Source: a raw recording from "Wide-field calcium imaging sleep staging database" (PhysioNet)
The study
A collection of widefield GCaMP recordings from 12 mice at 16.81 Hz, cut into 10 s epochs that the authors scored as wake, NREM sleep, REM sleep or artefact. This is mouse Ms12. The authors' scores for the six successive epochs are REM, REM, REM, awake, awake, awake, so the scored change falls at 30 s. The GCaMP line and any treatment are not given; no stimulus is mentioned.

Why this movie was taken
It is one of many recordings made for sleep staging from calcium images. This minute was picked to hold a change of state if there was one, not for what it shows, and may be uneventful. It is live imaging of the whole dorsal cortex, front apparently up, in a single panel. Grey level is processed GCaMP signal: mid-grey baseline, white +5.6%, black -5.6%, black outside the brain. The whole-brain mean appears to have been removed, so shared slow waves are hidden and regions can look opposed. Single cells are not resolved. There are 504 frames over 0 to 60 s, each the mean of 2, enlarged 4-fold. Scale not recorded; contrast is fixed within this movie only.

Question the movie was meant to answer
How, if at all, does the spatial pattern of cortical calcium signal vary over the minute and between the scored states?

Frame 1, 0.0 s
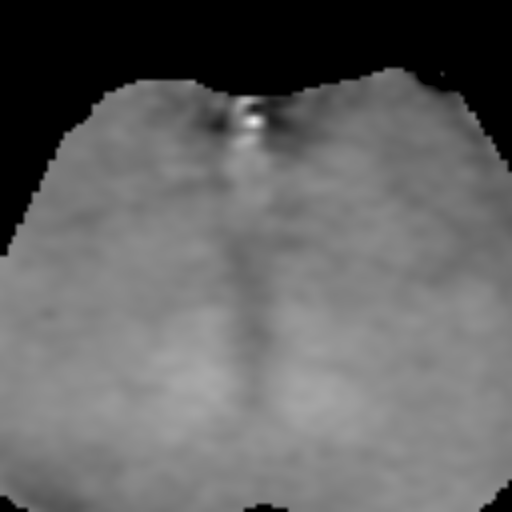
The system is the dorsal cortex of one mouse, both hemispheres in view from the frontal and motor areas, through somatosensory cortex, to the retrosplenial and visual areas at the back. GCaMP brightens when calcium enters active neurons, so each patch pools the spiking and synaptic activity of many cells and their processes. Thalamic input, long-range cortical links and callosal axons normally make matching areas of the two hemispheres rise and fall together. Brainstem and basal forebrain neuromodulators shift these patterns between sleep states: in REM, cholinergic tone is high while noradrenergic and serotonergic neurons are nearly silent, and in other mouse work retrosplenial cortex is often strongly active. The movie asks whether the pattern reorganises as scored REM gives way to wake at 30 s.

This first epoch is scored REM. Most of the cortex sits near baseline, but paired posteromedial patches, probably retrosplenial and neighbouring medial visual or parietal cortex, are modestly raised on both sides of the midline. That fits REM but cannot establish it from one frame, and with the brain mean removed it is only relative activity. The dark midline probably follows the sagittal sinus; the sharp bright-dark cluster at the frontal midline looks more like vessel or motion signal than neuronal firing.

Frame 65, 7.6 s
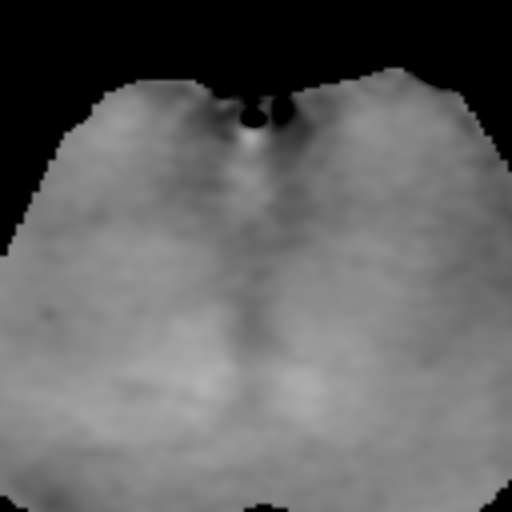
The retrosplenial and neighbouring medial parietal or visual areas stay relatively active throughout this stretch of scored REM, and their level rises and falls over seconds without lapsing. The paired patches peak near 1.2 s at about 1.9%, dip to about 0.9% near 3 s while the raised zone spreads forward beside the midline into central cortex, recover by 4 s, and stand at about 1.4% again at 7.6 s. The two sides fluctuate closely together, which suggests shared drive or callosal coupling. In other work, retrosplenial cortex receives hippocampal-formation and anterior thalamic input and is engaged with REM theta; that could sustain this activity, but theta itself is too fast to follow here. In mice imaged through REM, retrosplenial cortex was the most active dorsal area (PMC9653484).

Both anterolateral frontal areas, probably motor cortex, have been slightly raised since about 3 s, beside persistently lower medial frontal bands, so frontal cortex is not uniformly quiet. REM blood-volume surges could contribute if haemoglobin correction is incomplete. The frontal midline cluster flips sign repeatedly, strengthening the vessel or motion reading. No lasting reorganisation is evident.

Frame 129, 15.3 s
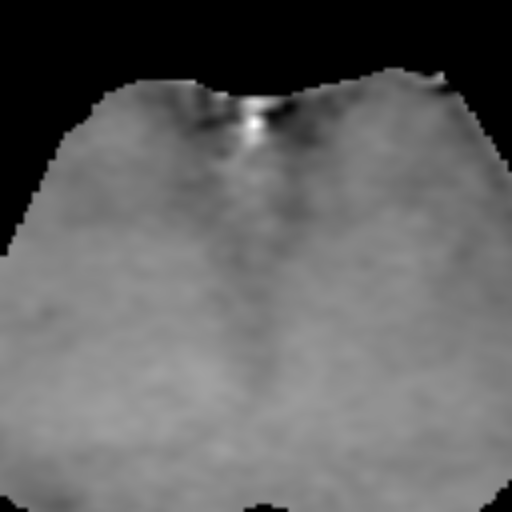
The retrosplenial and neighbouring medial cortex fluctuates around a raised level in this scored REM, with one clear burst. Its paired patches ease to about 0.9% near 9 s, rise sharply from 10.5 s to a peak of nearly 1.9% on both sides at 11.0-11.2 s, and sink to their lowest, about 0.5%, at 14.0 s before recovering to about 1% by 15.3 s. Lateral posterior cortex, probably visual, joins the burst on both sides but rises more than twice as much in one hemisphere, so callosal coupling or shared drive did not make the response symmetrical.

A passing volley of thalamic or hippocampal-formation input could recruit these areas together, and the visual signal halving within about 1 s is compatible with GCaMP calcium decay once firing drops. Phasic REM events are one possible trigger, but no eye or EEG record tests that. Lateral frontal cortex dips by about 1% at the peak, which mean removal could partly create.

At 14.0 s a faint patch appears in anterolateral cortex, near the probable motor-somatosensory border, in the other hemisphere and lasts under half a second, so it may be only fluctuation. The flatter map then shows less regional contrast, not necessarily a quieter cortex. REM scoring continues, so weakening of the posterior patches does not by itself mark waking.

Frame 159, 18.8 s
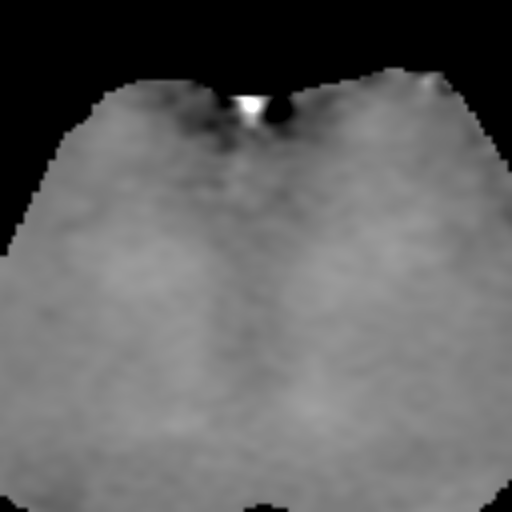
The posterior cortex produces another brief burst within scored REM, followed by a separate, one-sided event in probable somatosensory cortex. At 15.9 s lateral posterior cortex, probably visual, rises to about 1.9% in one hemisphere and 1.1% in the other, with medial patches near 1.5% on both sides; most of this has faded by 16.5 s. Such a short rise suggests a brief volley of input followed by GCaMP decay. In mice, occipital calcium activity in REM follows pontine waves (PMC9653484); a similar volley is possible here but untested. Frontal cortex looks lower at the peak, but mean removal could create part of that.

About 0.8 s later, a focal patch of central cortex, probably somatosensory, climbs to about 1.4% in the hemisphere that had led the visual burst, while its partner stays near 0.4%; it is gone by 17.2 s. One-sided sensory feedback, as from a REM twitch of the opposite side of the body, could do this, though no body record tests it. Retrosplenial cortex meanwhile sinks to its lowest so far, about 0.2% near 17.9 s, and by 18.8 s central cortex is mildly raised on both sides. The raised midline frontal band from 15.9 to 18.3 s adjoins the unstable cluster, so it is probably at least partly vascular or motion signal.

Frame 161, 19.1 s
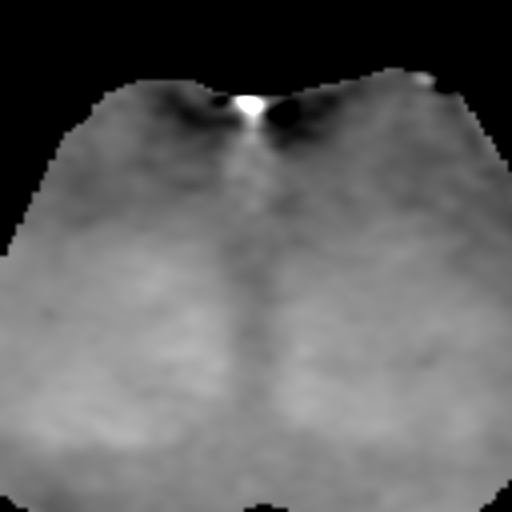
The cortex is splitting into a strongly active posterior half and a lower frontal half, still within scored REM. In about 0.25 s retrosplenial, parietal and probable visual cortex rise together on both sides: medial cortex climbs from about 0.7 to 1.6%, and lateral posterior cortex from 0.3 to 1.7% in one hemisphere and 1.1% in the other. Both zones are already climbing at 19.0 s, so no medial-to-lateral spread can be resolved. Probable somatosensory cortex hardly joins, rising slightly on one side and falling on the other, so this is a new posterior event rather than growth of the weak central rise. The speed fits GCaMP reporting a burst of firing, and is faster than most blood-volume changes. Widespread thalamic input, spread by cortical and callosal links, could recruit these areas together.

Lateral frontal cortex, probably motor, falls by about 1.3% on both sides over the same interval. Inhibition or withdrawn input could cause this, and motor cortex is relatively suppressed in mouse REM (PMC9653484), but removing the brain mean would also push frontal areas down if the posterior rise dominates. The frontal midline cluster and a spot at the frontal edge also change, so a small movement, perhaps a REM twitch, may contribute.

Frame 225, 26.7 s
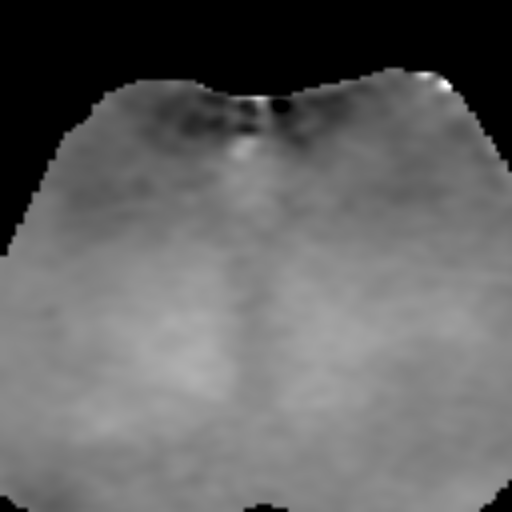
The posterior cortex now holds a raised lead for several seconds, made of two strong pulses and a slow decline rather than one brief burst. Retrosplenial and medial parietal cortex peaks near 19.6 s at about 2.4 and 2.1% on the two sides, with probable visual cortex at 2.2 and 1.5%; visual cortex sags near 20.3 s, then both zones surge again at 21.0-21.5 s. Lateral frontal cortex, probably motor, stays 1-2% low. By 22.9-25 s retrosplenial cortex has settled near 1.1-1.3%, about where it stood in the opening seconds, while central cortex stays mildly raised and frontal cortex low. A small medial posterior recovery near 26.5 s is stronger in one hemisphere.

GCaMP decay after one volley would not last this long, nor would a single twitch, and the second pulse points directly to renewed input. Cholinergic drive with thalamic and hippocampal-formation input to retrosplenial cortex could sustain it. Over seconds, uncorrected blood-volume change becomes a stronger alternative, and thin vein-like lines look darker than the tissue beside them at 20-22 s; mean removal may still exaggerate the frontal low. The pattern predates the scored change to waking, so it cannot by itself signal arousal.

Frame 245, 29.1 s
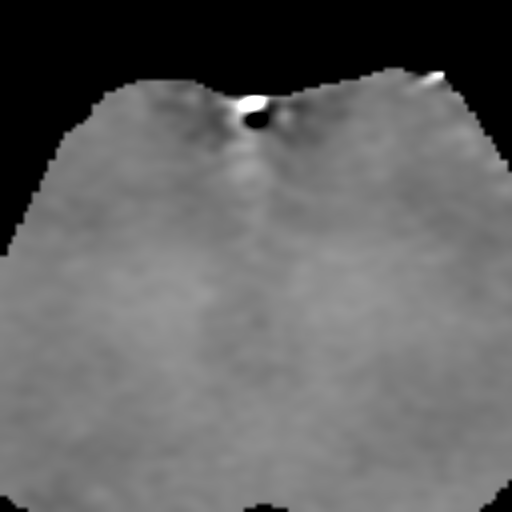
The posterior cortex is losing its sustained lead, and the division from frontal cortex dissolves over about 2 s, just before the scored change to waking. Retrosplenial and visual cortex weaken: medial patches fall from about 1.3% at 26.5 s to 0.6% by 27.6 s and 0.4% at 29.1 s, and visual cortex reaches baseline. Probable somatosensory cortex does not follow. It keeps about 0.6-0.8% on both sides throughout, as it has since the posterior surge, so it is now the most raised area, though faint. Lateral frontal cortex, probably motor, climbs from about -1.3 to -0.3% over the same period, as expected if mean removal had exaggerated its low.

Input to the posterior areas is probably tapering, since a sudden stop should leave mainly the quicker GCaMP decay; slow blood-volume recovery could look similar. Falling REM drive before arousal is possible, and because scoring uses 10 s epochs, the true transition need not sit at 30 s. However, similar lulls near 14 and 18 s did not end scored REM. The raised frontal midline band persists beside the unstable cluster, so it remains doubtful as neuronal activity.

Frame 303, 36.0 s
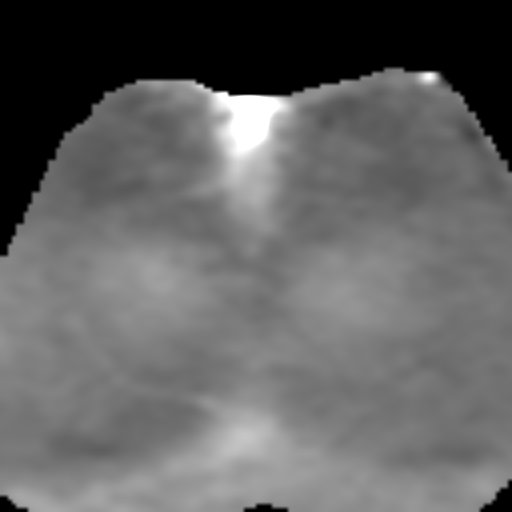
The cortex shows no abrupt reorganisation as the 30 s scoring boundary passes; a clear change comes only about 4-6 s into scored wake. Probable somatosensory cortex carries its weak rise across the boundary and declines slowly to about 0.4% by 33.8 s, when the map is nearly flat. From about 34.2 s lateral frontal cortex starts to fall, and at 34.8 s paired somatosensory patches jump to about 1%, perhaps limb and trunk areas receiving feedback from movement on awakening, though no body record tests this. Visual cortex follows with a brief rise near 35.0 s, then retrosplenial cortex begins to drop from about 35.4 s and is slightly below the brain mean by 36.0 s. The frontal fall reaches about -1.2%, partly perhaps through mean removal.

Meanwhile a frontal midline wedge brightens and saturates from about 35.4 s, and a posterior midline triangle peaks near 2% at 36.0 s, continuous with the back edge. Thin vein-like lines converge on the triangle; darker than nearby tissue at 20-22 s, they are now brighter. That favours blood leaving sinuses and draining veins, or brain displacement, over firing. In other mouse work, arterioles dilated in REM constrict within seconds of waking (PMC7758068), and draining and meningeal veins lose haemoglobin at locomotion onset (PMC11931294); less absorption would brighten the signal. Midbrain activity behind the cortex could still contribute.

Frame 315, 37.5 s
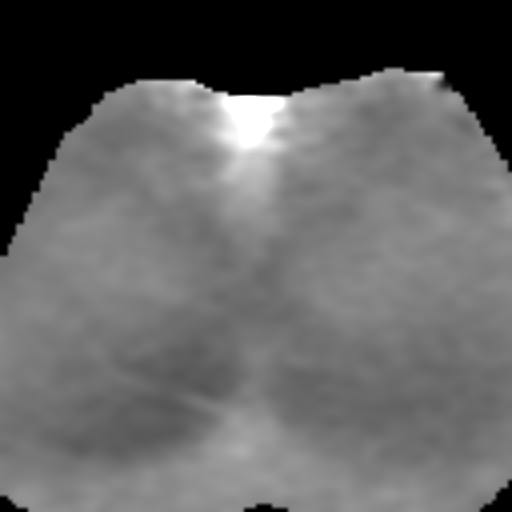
The cortex is now reversing its REM layout: retrosplenial and medial visual areas drop well below the brain mean. Most of the fall happens between about 36.3 and 36.9 s, when retrosplenial cortex goes from -0.3 to about -1.2% in one hemisphere and to about -0.8% in the other, and the low persists at 37.5 s. Mean removal subtracts equally everywhere, so it cannot create that asymmetry. Waning hippocampal-formation and thalamic input, or local inhibition on arousal, could lower firing there; incompletely corrected local blood volume could also darken it.

The probable somatosensory patches lose their focal peaks and settle near 0.3-0.4%, one hemisphere spreading laterally and forward as the other fades. Lateral frontal cortex, probably motor, climbs from about -1.2% back to baseline, about 0.7 s earlier on one side than the other. Sensorimotor links engaged by movement may drive this recovery, though mean removal could supply part of it; the difference in timing between sides it could not.

The frontal midline wedge stays saturated while the posterior triangle loses more than half its excess. Because neighbouring retrosplenial cortex is falling, firing there is now a poorer explanation for the triangle than blood or displacement.

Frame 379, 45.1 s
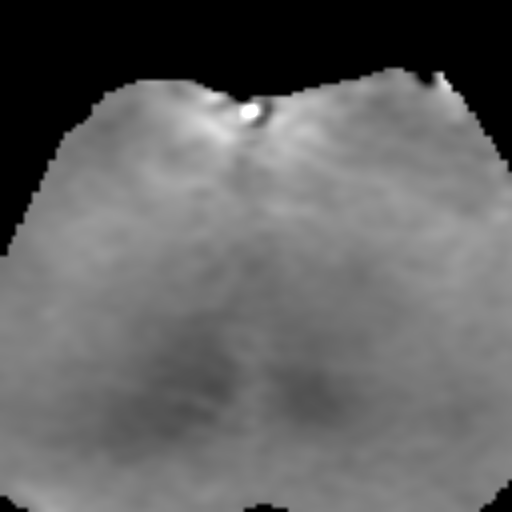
The cortex is settling into a waking layout opposite to that of REM: retrosplenial and adjoining medial parietal and visual areas stay below the brain mean, while frontal cortex comes to sit above it. The change comes in steps. The posterior low eases slightly at 38-39.9 s and deepens a little near 40 s, when probable somatosensory cortex also loses its last rise within about 1 s. A larger step follows at about 42.5-44 s: retrosplenial cortex falls to about -1.7% in one hemisphere and -1.35% in the other, the low reaches forward into medial central cortex, and medial and lateral frontal areas climb together. By 45.1 s it is concentrated in two paramedian patches, still larger in one hemisphere.

Lasting about 8 s and deepening, it looks more like a sustained change in drive than GCaMP decay after a burst. Hippocampal-formation and thalamic input to retrosplenial cortex has probably fallen, while arousal or movement may engage motor areas; motor cortex is relatively the most active area in awake mice (PMC9653484). Local blood-volume change remains possible, and mean removal could exaggerate the frontal rise.

The posterior triangle brightens once more near 39.5-40 s, then fades and passes below baseline by 43-45 s, before the frontal wedge breaks up after about 44 s into a bright spot edged by a dark rim. The dark rim favours displacement at the front; the triangle's reversal fits blood returning to the sinus.

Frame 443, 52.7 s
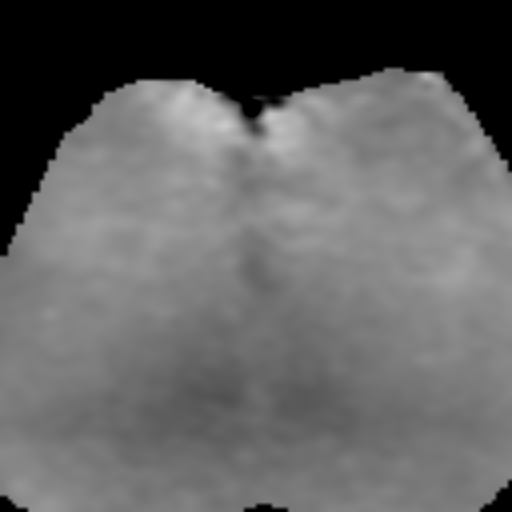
The cortex holds its waking layout, with retrosplenial and adjoining medial parietal and visual areas still below the brain mean about 16 s after the low deepened. The low is deepest around 48-50 s, near -1.75% in one hemisphere and -1.5% in the other, then eases slightly and becomes more even. That persistence favours a maintained change in input over a passing arousal response, though slow local blood-volume change could also last this long. By 52.7 s it has drawn back from medial central cortex and forms a posterior band reaching weakly into probable visual cortex on both sides. Probable somatosensory cortex turns as this happens, climbing on both sides from about -0.2% at 49 s to just above the mean, so sensory drive may be returning, although easing of the posterior low would leave mean removal pushing it down rather than up.

Medial frontal cortex, perhaps secondary motor, stays raised by over 1% on both sides while the midline cluster between flips sign repeatedly. The flanks do not follow those flips, so waking motor activity may contribute, although slower vascular signal remains possible. A thin dark midline streak stands out from about 50 s, clearest at 52.7 s: its frontal part dims while, farther back, the flanking cortex recovers around it. It is probably the sagittal sinus refilling or shifting slightly, rather than neurons falling silent.

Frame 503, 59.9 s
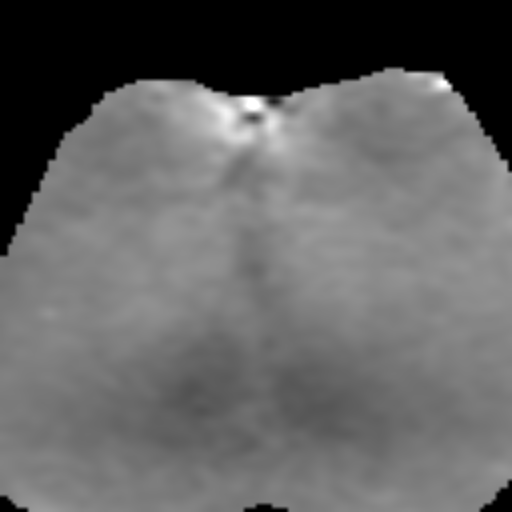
The cortex ends the minute still in its waking layout: retrosplenial and adjoining medial parietal and visual areas remain below the brain mean about 23 s after the low deepened. The low relaxes only a little, to about -1.3 to -1.4%, with tiny fluctuations and neither hemisphere leading consistently, so reduced hippocampal-formation or thalamic input is probably maintained. A slow blood-volume shift remains possible.

Probable somatosensory cortex is the area still changing. It climbs on both sides from about 0.3 to 0.5-0.7%, returning to the level it held late in scored REM, so it does not share the posterior reversal. Waking touch and body feedback could drive it, but nothing here records movement. Lateral frontal cortex, probably motor, stays a few tenths of a percent above the mean, with its anterior edge hovering near baseline, so motor drive has not clearly withdrawn.

The medial frontal rise is weaker than at its height but remains about 1% on both sides of the flickering cluster, so a motor contribution is still possible. The midline streak persists, and a dark oblique branch near the frontal midline, clearest from 58.7 s, looks like a vein.

Overall, the posterior cortex moves from fluctuating but raised in REM to persistently low in wake, beginning about 5-7 s after the scored boundary; one transition cannot show that this is typical.

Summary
The dorsal cortex of this mouse combines thalamic, hippocampal-formation, long-range and callosal input under brainstem and basal forebrain neuromodulators, and GCaMP reports the pooled regional result. During scored REM, retrosplenial and neighbouring medial parietal or visual cortex stayed above the brain mean on both sides, with bursts near 1.2, 11.1 and 15.9 s and lulls near 14 and 18 s. Visual bursts were stronger in one hemisphere, and a one-sided somatosensory event followed at 16.7 s. From 19 s posterior cortex surged in two pulses to above 2% while frontal cortex fell, then declined to about 0.4% by 29.1 s.

The cortex did not reorganise at the 30 s boundary. Lateral frontal cortex began to fall near 34.2 s, probable somatosensory patches peaked at 34.8 s, midline frontal and posterior signals jumped from about 35.4 s, and retrosplenial cortex fell over the next 1.5 s. A second step at 42.5-44 s took it to about -1.7%, as frontal cortex rose, and it was still near -1.4% at the end. Reduced hippocampal-formation or thalamic input after arousal probably sustained this, though slow blood-volume change could contribute.

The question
The movie answers this partly. The spatial pattern does vary: posteromedial cortex is raised in scored REM (0.0 s; strongest 19-22 s; weakest near 18 s) and persistently low later in scored wake (37.5 and 59.9 s), the two layouts being close to opposites. The change does not coincide with the score. The REM layout fades from 26.7 s, the map is nearly flat around 29-34 s, and the reversal comes 5-7 s after 30 s, with a second step at 12-14 s; 10 s epochs leave the true waking time uncertain. The direction agrees with other mouse imaging, where retrosplenial cortex is relatively most active in REM and motor cortex in wake (PMC9653484), and with two recordings of another mouse in this collection that contain REM. All-wake recordings of this mouse show no such posterior low, probably because each recording is shown relative to its own baseline, so the low may be ordinary wake seen against REM. Mean removal makes every level relative, so overall activity cannot be compared between states. Incomplete haemoglobin correction or movement could shape part of the pattern.

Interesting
1. The posterior low begins heavier in one hemisphere (37.5 s) and is more even by 59.9 s. The same hemisphere gave the larger visual bursts in REM (11, 15.9 and 19 s). It may receive stronger phasic drive, or have stronger indicator or optical signal. I am confident of the asymmetry, not its cause. Repeated awakenings with separate haemoglobin and expression maps and bilateral electrodes would test it.

2. Probable somatosensory patches peak at 34.8 s, about 0.6 s before retrosplenial cortex starts to fall. Movement feedback on waking could drive them and help trigger the switch. The order is fairly clear; the link is a guess, and lateral frontal cortex had begun to fall first. Body video, EMG and whisker or limb mapping would test it.

3. A frontal midline wedge and posterior triangle brighten from about 35.4 s, and thin vein-like lines joining the triangle turn from darker than nearby tissue (20-22 s) to brighter. Waking may shrink venous volume or shift the brain. Similar midline patterns appear in all-wake recordings of this mouse, so they are not specific to awakening. I am fairly confident this is mainly non-neuronal, but not which process. Reflectance imaging, a calcium-insensitive fluorophore and motion tracking would separate them.

